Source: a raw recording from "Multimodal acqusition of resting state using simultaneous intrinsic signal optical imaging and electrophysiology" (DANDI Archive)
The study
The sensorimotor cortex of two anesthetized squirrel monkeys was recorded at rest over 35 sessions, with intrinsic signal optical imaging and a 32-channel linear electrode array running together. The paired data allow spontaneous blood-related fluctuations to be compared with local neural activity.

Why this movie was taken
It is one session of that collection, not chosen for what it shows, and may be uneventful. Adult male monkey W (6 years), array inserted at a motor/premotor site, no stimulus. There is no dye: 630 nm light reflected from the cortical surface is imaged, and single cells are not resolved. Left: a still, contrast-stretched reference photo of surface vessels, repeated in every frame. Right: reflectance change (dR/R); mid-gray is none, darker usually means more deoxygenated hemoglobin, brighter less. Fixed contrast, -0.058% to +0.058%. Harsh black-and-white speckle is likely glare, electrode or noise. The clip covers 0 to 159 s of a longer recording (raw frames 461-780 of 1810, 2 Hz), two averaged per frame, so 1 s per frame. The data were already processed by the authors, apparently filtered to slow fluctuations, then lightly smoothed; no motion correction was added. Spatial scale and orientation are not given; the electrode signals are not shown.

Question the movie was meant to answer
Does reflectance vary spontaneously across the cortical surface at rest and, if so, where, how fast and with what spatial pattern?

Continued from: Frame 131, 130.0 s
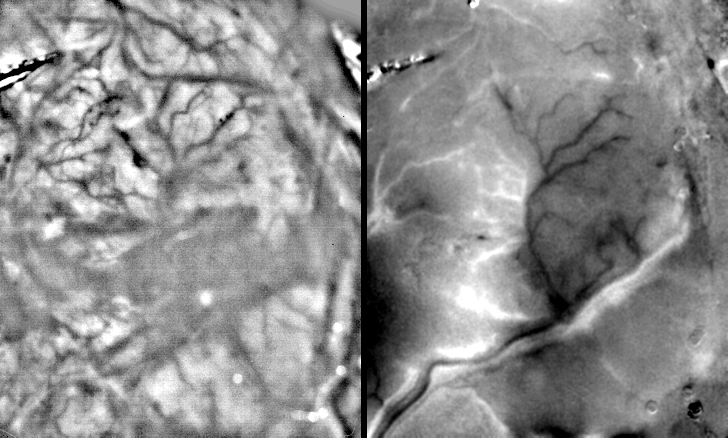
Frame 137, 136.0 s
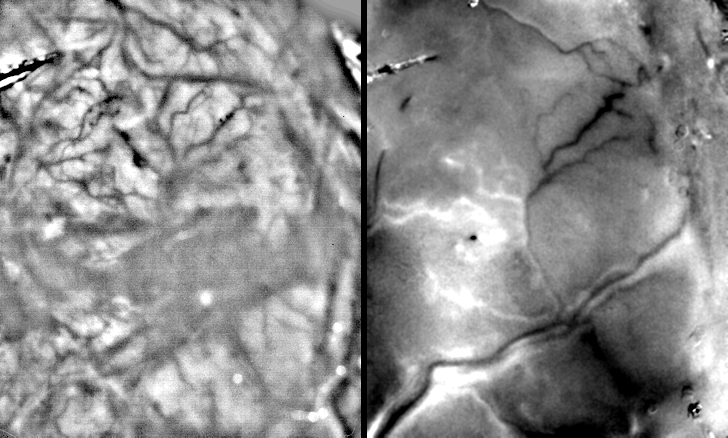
The rounded territory reoxygenates, probably on renewed inflow, while the branches above it go the other way. Its tissue is dark until about 132 s, clears between 133 and 135 s together with the looping vessel, and is slightly bright by 136 s. The oblique branch instead deepens from 134 s, most strongly at its far end, as a nearby far-edge vessel darkens too. Dilating arteries feeding a clearing bed would fit, as would veins draining late. The upper rim stays dark while the lower rim fades; dilution by brighter tributaries could reconcile this with drainage.

Across the large vessel, a dark wedge appears at a tributary's mouth at 131 s, deepens there, then extends outward by 134–136 s, replacing the tributary's light segment. Darkness spreading away from the junction contradicts simple delivery into the large vessel, so my 34 s and 42 s tributary reading is insecure here; local inflow or volume change is possible. In the large vessel's distal segment, the broad light band narrows as dark lines appear, as if its streams were changing oxygenation, though movement could contribute.

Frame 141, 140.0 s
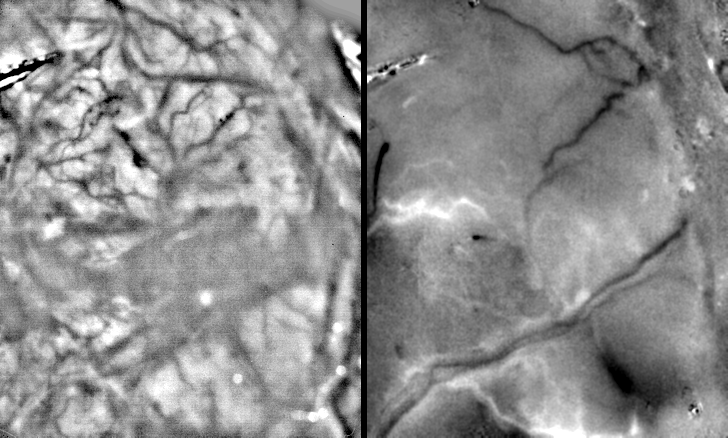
The rounded territory stays well oxygenated and its vessels catch up, compatible with a renewed capillary bed draining into veins late. Its tissue brightens further toward the large vessel. The arching branch weakens steadily and the upper rim fades by 140 s. The oblique branch is darkest around 136–137 s and starts to weaken from 138 s, while the far-edge vessel it meets is still darkening to about 139 s, so these vessels probably serve beds in different phases.

Across the rim, deoxyhemoglobin or blood volume rises again: tissue beside the rim falls below baseline, the brightness of the rest drains away through 140 s and the lower and middle tributaries fade with it, while the main upper trunk stays bright. Only that trunk lags its tissue, as a collecting vein would.

On the large vessel's opposite side, the dark wedge clears from the junction outward, with a light line along its edge from 138 s, leaving an isolated dark core. Its darkening also moved outward, so a phase gradient in local inflow or volume fits better than drainage here. Distal tissue and a tributary brighten. In the large vessel, the contrast between light and dark bands softens, consistent with its inflowing streams becoming more alike.

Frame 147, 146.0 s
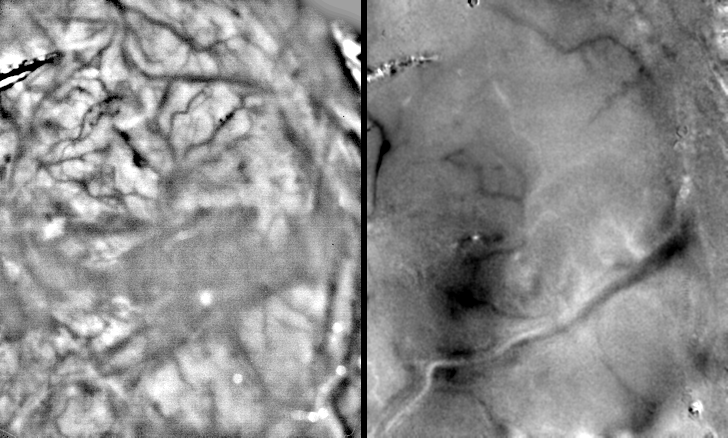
The territory across the rim deoxygenates strongly, probably because inflow falls in a capillary bed beside the rim. Its dark patch deepens in place from 142 s into a spiky focus by 145–146 s, with short dark branches reaching toward the rim; extra local blood volume would look similar. The smaller tributaries cross baseline with the tissue at about 140–142 s, but the main upper trunk, still bright at 141 s, fades only by 144–145 s, as a downstream collecting vein would. Fine branches beyond it darken from 142 s, while a small area just inside the rim brightens. The change is therefore local in pattern, although a pressure change shared by the whole field couldn't be seen in data balanced around zero.

In the rounded territory, the oblique branch clears by 144–145 s, about 9 s after the rounded tissue, and the arching branch has turned bright by 146 s, which suits late-draining veins.

The large vessel's dark core gives way to a light band from 143 s, consistent with better-oxygenated inflow, while tissue darkens on both sides of its proximal segment and its distal end darkens. On the opposite side, the dark core clears as the bright tributary turns dark.

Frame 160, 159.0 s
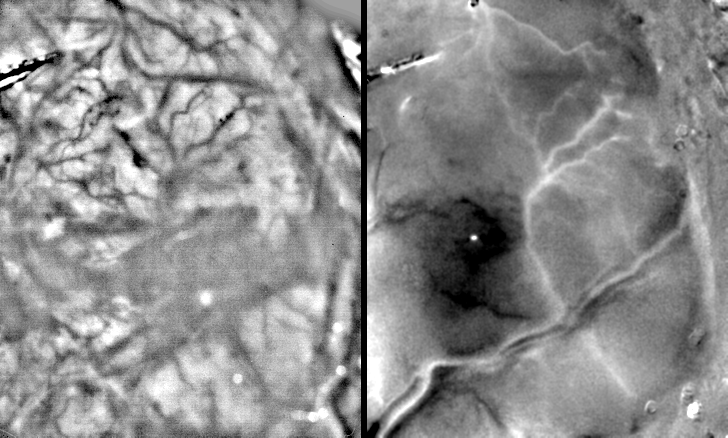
The territory across the rim completes another cycle with a wider dark area. The dark patch fades from 150 s and tissue nears baseline by 152–154 s, probably as inflow recovers, while upper tributaries fade last. From about 156 s deoxyhemoglobin or blood volume rises again, first and most strongly higher beside the rim; the earlier lower focus then darkens again too, almost as deeply, with the lower trunk dark by 159 s. It is still deepening as the clip ends. Two neighbouring spots that darken in a changing order suggest loosely coupled arteriolar domains, not one fixed oscillator.

In the rounded territory, tissue near the large vessel is brightest around 148–149 s and then dims. The oblique and arching branches fade to dark by 154–155 s, then brighten with the rim into one tree reaching the large vessel by 159 s. Late drainage of oxygenated blood fits. However, far-edge branches brighten from 152 s while tissue between them darkens, as constricting arteries would also produce, so vessel identity stays unresolved.

Opposite, brightness starts at the tributary's mouth by 148–150 s and extends outward by 152–155 s, again against simple drainage there. The large vessel's dark distal end breaks into light and dark bands, consistent with streams carrying differently oxygenated blood, though movement remains possible.

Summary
Resting sensorimotor cortex depends on arterioles that set local inflow, capillary beds that lose oxygen to tissue, and veins that collect the blood. At 630 nm, this movie shows that balance wandering without a stimulus. The small branching territory, which lies across the rim from the rounded one, darkened around 5, 23 (weakly), 38, 72, 98, 117 and 146 s, and again at the end. The rounded territory darkened around 18, 34, 50, 69 (weakly), 84 and 131 s, with shallow dips between. These swings probably reflect falling and recovering inflow, though blood volume could contribute. The two sides were sometimes opposite and sometimes together, as at 100–103 s, with no consistent relation. The branching territory also split: at 124–125 s its lower half was bright while its upper half darkened. Small branches mostly changed within a second or two of their tissue, sometimes first; a few collecting vessels lagged by about 3 s or more. The oblique and far-edge vessels I first took for an artery are dark in the 630 nm reference, which favours veins, but vessel identity remains unresolved. By 159 s a bright vessel tree reached the large vessel beside a dark territory across the rim.

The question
Partly answered. Reflectance clearly varied across tissue and vessels without stimulation, and individual territories often reversed within 3–7 s. Recurrence was irregular, with intervals from about 10 to over 30 s. About two thirds of the fluctuation power lay at 0.01–0.045 Hz and under a fifth at 0.06–0.09 Hz; even in the rounded territory, repetition was weak at 15 s and clearer near 33 s, so no steady 0.07–0.08 Hz rhythm is established. Two other sessions have nearly the same frequency range, so filtering probably shapes it. Hyperspectral imaging of human cortex likewise found local regions with their own slow frequencies, 0.044–0.082 Hz in one patient (PMC6099526). The pattern was a patchwork with vessel-defined borders and branching vessels. Whether a global change accompanied it can't be judged: the field average stays almost exactly zero, as if shared signal had been removed, and such processing can itself create opposite-signed neighbours (PMC5489207). Frames at 34, 79, 125 and 159 s show the patchwork best; the 0 s frame shows mainly vessel contrast. Margin brightness limits some regions. Coherent movement of the whole field explains little of the contrast, but local movement isn't excluded. Neural origin can't be judged without the electrode signals.

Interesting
First, parallel light and dark bands run along the large vessel, most tellingly at 128–130 s, when they continued from different tributaries. They could be unmixed streams of differently oxygenated venous blood. Confidence is moderate, because caliber change or local movement could make similar edges. Motion-corrected multiwavelength imaging with laser speckle or Doppler flow would test this.

Second, the dark focus across the rim returned about 13 s later (146 to 159 s) over a wider area, starting higher but darkening the earlier spot as well, within a territory that had split at 124–125 s. Neighbouring arteriolar domains may be only loosely coupled. Confidence is low to moderate from so few cycles; the full unfiltered recording, compared with two-photon arteriole diameters, could test it.

Third, the oblique branch cleared about 9 s after the rounded tissue (135 to 144 s), but only about 2 s after it near 90 s, and the two are weakly correlated overall. At 119–125 s it changed with the far-edge vessel instead, so it may drain a different bed. Opposite the large vessel, changes spread outward from the junction. Confidence that any of this is venous transit is low; dye-bolus angiography could identify vessels, flow direction and transit time.

